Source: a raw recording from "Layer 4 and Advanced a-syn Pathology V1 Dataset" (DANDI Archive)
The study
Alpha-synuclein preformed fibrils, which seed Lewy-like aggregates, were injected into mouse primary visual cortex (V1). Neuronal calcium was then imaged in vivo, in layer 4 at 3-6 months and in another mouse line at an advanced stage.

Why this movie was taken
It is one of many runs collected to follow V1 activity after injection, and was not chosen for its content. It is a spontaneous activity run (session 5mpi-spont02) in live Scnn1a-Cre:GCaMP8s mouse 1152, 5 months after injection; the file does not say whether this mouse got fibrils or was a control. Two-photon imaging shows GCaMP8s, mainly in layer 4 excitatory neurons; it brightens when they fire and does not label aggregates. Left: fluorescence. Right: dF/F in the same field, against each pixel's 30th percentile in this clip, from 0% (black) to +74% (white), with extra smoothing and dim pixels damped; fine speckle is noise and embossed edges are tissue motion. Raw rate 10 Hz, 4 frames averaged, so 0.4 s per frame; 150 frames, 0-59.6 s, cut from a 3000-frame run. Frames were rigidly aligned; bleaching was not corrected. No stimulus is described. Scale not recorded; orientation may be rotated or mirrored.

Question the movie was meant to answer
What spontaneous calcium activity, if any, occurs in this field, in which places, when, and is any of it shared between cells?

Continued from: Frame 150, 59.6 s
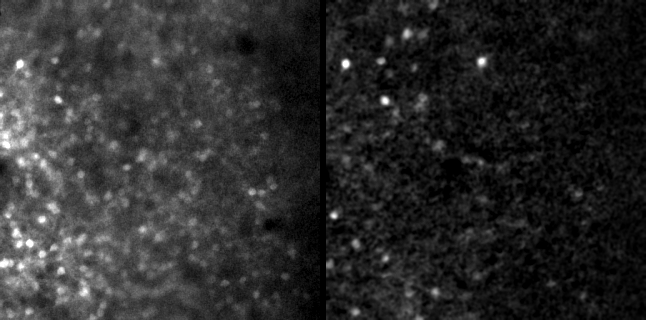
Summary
Layer 4 excitatory neurons relay thalamic input and excite one another, and GCaMP8s reports the calcium that enters as they fire. Without a described stimulus, activity was mostly sparse and moved among scattered cells. Two neurons were strongly active at 0 s but soon diverged. A cluster was active at about 11-16 s, three interior cells came on together at 22-24 s, and two distant cells peaked together at about 25 s. More cells switched on at 31.2-32.0 s during a field-wide brightening, and several peaked near 34 s. One neuron then stayed active, with a weaker spell at 45.6-47.6 s and a dip near 54 s, from about 33.6 s to the end, far longer than the indicator's decay, so it probably kept firing. Other sets came and went until 56.8-58.4 s, when about twenty sites were active at once against a typical seven.

The diffuse signal rose and fell repeatedly, often within 0.4-1.2 s. The fine pattern of resting somata barely changed at these steps and tissue shifts stayed below a pixel, so neuropil activity is the likeliest source; a general brightness change is not excluded. In mouse V1, neuropil modulations are coherent over at least 200 µm and depend on brain state [PMC5519560]. Many cells fired while the diffuse signal was nearly absent, so their bursts were not simply contamination.

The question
The movie answers this partly. Spontaneous activity clearly occurs: single neurons or small groups light up across the field, commonly for one to several seconds and sometimes much longer. It is seen at 0, 31.2, 43.2 and 59.6 s, and most cleanly at 48.4 s, when active somata stand out against a dark background. More detected cells lie in the brighter tissue, but dim pixels were damped, so this may not reflect the true distribution.

Most pairs of cells are unrelated, yet some activity is shared: three interior cells are active together at 22-24 s and again at 54-57 s, and the joint activity at 56.8-58.4 s exceeds chance. Onsets and endings usually differ, so the source of the sharing is not established, and unknown treatment prevents any conclusion about pathology. Elsewhere, layer 2/3 neurons of somatosensory cortex became more active and more synchronous nine months after fibril injection into the striatum [PMC8643497], but no such comparison is possible here.

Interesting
1. The same neurons are reused. Three interior cells, two of them close neighbours, burst together at 22-24 s and again at 54-57 s, and their signals correlate at about 0.7 even after residual motion and the diffuse signal are removed, well above time-shifted versions. I am confident of the reuse, moderately so of an ensemble, because the evidence is mainly two episodes in one minute. Test pairwise correlations across all 3000 frames.

2. The compact cell is steadily bright in raw fluorescence until about 36 s, loses about half its contrast by 45 s, recovers partly at 47.2-48.0 s and dims again. It stays in place, and its resting neighbours hold their brightness, so its own calcium probably fell, as if tonic firing ended; a small local focus effect is less likely. dF/F hides this because the cell sets its own baseline. A calcium-independent red marker or targeted electrical recording could settle it.

3. Somatic bursts continue when the diffuse signal is nearly absent, as at 48.4 s. Local firing may be partly independent of neuropil activity. My confidence is high for the bursts, moderate for neuropil quieting. Test with pupil and locomotion recordings, axonal calcium imaging and a calcium-insensitive reference channel.

